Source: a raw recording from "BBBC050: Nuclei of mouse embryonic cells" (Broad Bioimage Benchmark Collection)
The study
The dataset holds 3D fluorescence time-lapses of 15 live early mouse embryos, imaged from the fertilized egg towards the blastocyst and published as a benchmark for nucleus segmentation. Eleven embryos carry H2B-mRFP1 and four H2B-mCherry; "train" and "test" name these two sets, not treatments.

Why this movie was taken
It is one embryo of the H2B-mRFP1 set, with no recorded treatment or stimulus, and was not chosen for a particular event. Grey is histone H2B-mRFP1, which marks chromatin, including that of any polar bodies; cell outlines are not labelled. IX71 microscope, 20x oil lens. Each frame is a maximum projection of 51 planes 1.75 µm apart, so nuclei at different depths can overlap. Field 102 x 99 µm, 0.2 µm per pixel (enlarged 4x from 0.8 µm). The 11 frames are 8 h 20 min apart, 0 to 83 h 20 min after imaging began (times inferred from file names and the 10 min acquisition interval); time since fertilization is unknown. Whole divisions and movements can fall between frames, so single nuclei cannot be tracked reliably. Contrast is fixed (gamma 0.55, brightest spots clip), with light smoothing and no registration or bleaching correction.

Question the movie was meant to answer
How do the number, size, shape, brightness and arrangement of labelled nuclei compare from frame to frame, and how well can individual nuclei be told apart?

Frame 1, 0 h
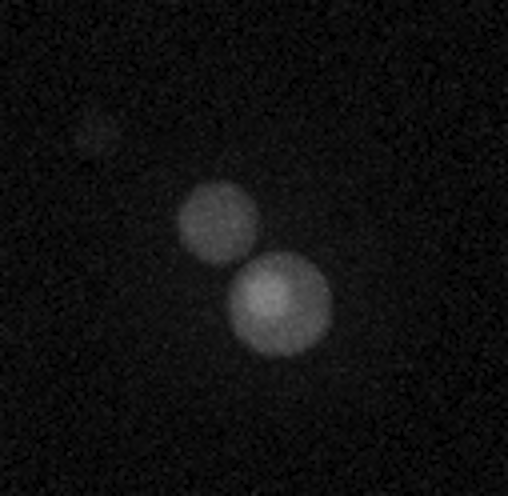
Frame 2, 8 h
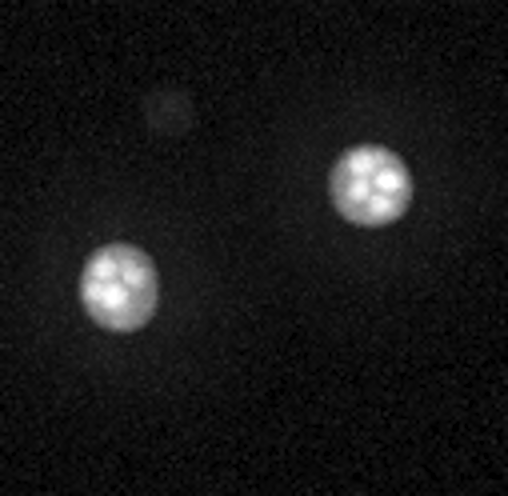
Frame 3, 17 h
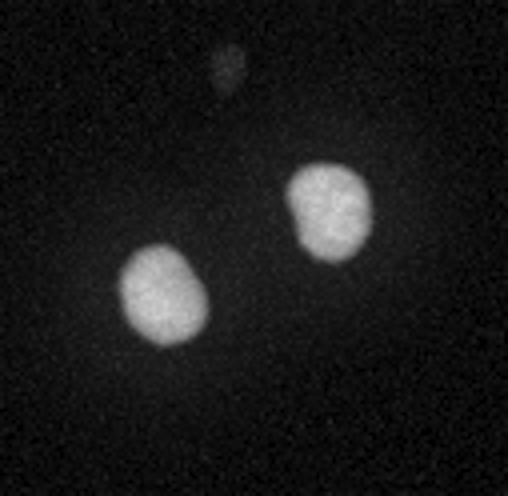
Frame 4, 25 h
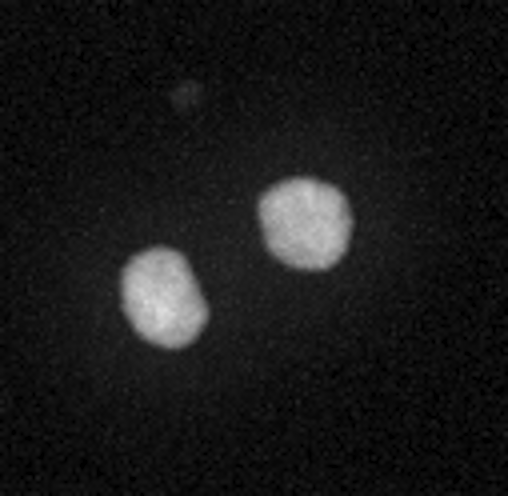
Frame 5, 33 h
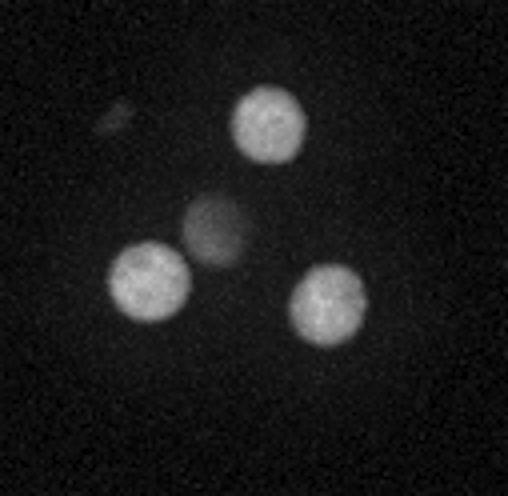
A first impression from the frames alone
H2B-mRFP1 gathers in one pronuclear patch, then in several bright foci, then spreads evenly by 17 h. Seen: one patch about 8 µm wide in the larger pronucleus only, then several 4-5 µm foci in both sister nuclei at 8 h, and none at 17 h although the chromatin between them is as bright or brighter. The loss therefore looks like redistribution rather than bleaching. Known: nucleolar precursor bodies have about this size, while late two-cell heterochromatin normally gathers into chromocentres, so a chromatin explanation would predict more foci rather than fewer. Inference: precursor bodies may hold surplus histone while chromatin has few free sites, and release it during or after DNA replication, before or around major genome activation. The asymmetry between pronuclei suggests a difference in body size, number or histone supply. The notes report similar features in other embryos of this set, so it recurs, but it could still be an artefact of excess tagged histone.

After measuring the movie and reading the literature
Tagged histone pools in early nuclear bodies
In four of four mouse eggs examined a fluorescent histone formed one large round patch in the bigger of the two parental nuclei, and in the two embryos imaged between divisions eight hours later it formed several smaller spots that had faded by 17 hours; it may be surplus tagged histone held in immature nucleoli, but no nucleolus or DNA marker was imaged to test that.

First, what could not be tested: there is no nucleolar marker, DNA dye, endogenous H2B, reporter-dose series, FRAP or single z plane. The identity of the bodies and the cause of their fading are inference.

What is seen: at 0 h the larger pronucleus holds one round body, 8.4 um wide, in 4 of 4 embryos. It is 2.5 times its surroundings in the main movie and 2.05-2.10 times in the others. A weaker body lies in the smaller pronucleus of 2 of 3 measurable embryos, so the main movie's strict asymmetry is not general. At 8 h, 4 of 4 two-cell interphase nuclei, from 2 embryos, hold three or four foci of mostly 4-5.6 um; the other two embryos are in mitosis. By 17 h the bright area has shrunk in the same 4 of 4 nuclei, from 49-65% to 2-14%. Uniform bleaching cannot change such ratios.

Several measurements go against a simple story. The level between foci rose in 3 of 4 nuclei by the lowest-contamination measure, but fell by median, 40th-percentile and smoothed measures. Mild maxima remain at 17 h, and foci of similar relative contrast appear at 25 and 42 h. One of six small later nuclei is as uneven as the 8 h ones. Published counts are about twelve precursor bodies per early two-cell nucleus and four to six per late pronucleus, not three or four and one.

Projection matters. It cannot easily create an unclipped body repeated in four embryos, but it can merge bodies, hide dark ones, and make a hollow heterochromatin shell look filled. A shell should have a bright rim; the profile instead falls from the centre, but I did not simulate this.

Nucleolus precursor bodies remain the best candidate, about 0.6: such bodies can fuse into one in zygotes, have about the right two-cell size, and heterochromatin compacts later rather than earlier. In 2 of 2 embryos caught at first mitosis the cytoplasm glows to the cell edge, so some reporter is unbound; these are different embryos from those with foci. The label comes from injected mRNA, so surplus tag is the plainest source. A physiological store released around replication or genome activation is untested (0.12).

The nearest paper opened is PMC6165600, where overexpressed H2B enters and leaves nucleoli of cultured cells. What may be new is only the zygote and early two-cell case. Ten searches and the passages read report no H2B inside zygotic precursor bodies, but figures could not be viewed and papers were not read whole. Practical caution: early H2B-mRFP1 brightness may not report chromatin alone.

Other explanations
(1) Dense or perinucleolar DNA: about 0.22. For: H2B marks chromatin; zygotic heterochromatin surrounds NPBs, and a maximum projection of a spherical shell can look like a filled disc; later foci, probably chromocentres, have similar contrast. Against: a shell should be brightest at its rim, whereas the profile falls from the centre in 4 of 4 (reasoned, not simulated); published heterochromatin compacts later, not earlier. (2) Incomplete decondensation after first mitosis, 8 h foci only: about 0.08. Against: 5 of 6 small four-cell-period nuclei are smoother (p99/p20 1.32-1.45); for: the sixth reaches 1.64 with 40% of its area above 1.3x, like 8 h nuclei, and that these six have just divided is my inference. It does not explain the 0 h patch. (3) Tagged-protein aggregates outside NPBs: about 0.07; the uniform 8.4 um size argues weakly against. (4) Overlap, blur, clipping or gamma as the whole cause: about 0.03; the 0 h patch is unclipped in the main movie and repeats inside separated pronuclei; at 8 h main has unclipped foci, but most Emb11 maxima clip. (5) Bleaching: excluded for the pattern change, since uniform bleaching keeps ratios.

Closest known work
Nearest opened: PMC6165600 (passages): H2B-ECFP in the nucleolus of about 40% of DLD1 cells, dependent on nucleolin, falling from ~35% of cells at 24 h to ~5% at 72 h; endogenous H2B also seen there. Same: tagged H2B enriched in a body, then lost, if these bodies are nucleolar. Differs: cancer cells, mature nucleoli, slower. Left as new: only the candidate case in zygote and early two-cell bodies. Others opened by passages: PMC6101414: NPBs fuse into one; H2B-mCherry used as chromosome marker, no H2B in NPBs reported in the passages. PMC3517311: NPB numbers, volumes and heterochromatin by stage, no H2B reporter. PMC5440048: eGFP-H2B mRNA in zygotes, nucleoli marked in a figure I could not view; no nucleolar H2B in the passages. PMC8194155: H2B-mCherry mobility, no NPB signal described in the passages. PMC8321678: H3.1/3.2 asymmetry around, not in, the NPB. PMC11065130: NPB review naming NPM2, nucleolin, SSRP1 and NOLC1 in nucleoli. PMC7348780: heterochromatin around NPBs. PMC7575569: source. Abstract only: PMC4997359 (nucleoplasmin stores histones), PMC3049323 (nucleolin and histone FRAP).

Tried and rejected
Mass balance between foci and nucleoplasm: rejected, because projections do not conserve signal, foci clip, and total display signal triples from 0 to 8 h in the main movie (1914 to 6183), so synthesis is not separable. The 1.3x detector with a 40th-percentile baseline under-detects at 8 h because foci raise the baseline (it finds none in one obviously focal Emb11 nucleus); replaced by low-percentile profiles, a choice made after seeing that failure. Emb02's smaller pronucleus discarded for overlap. Dark holes at 42 h not used to claim that the same bodies turn dark, as bodies cannot be tracked. Shell-versus-solid simulation was not run.

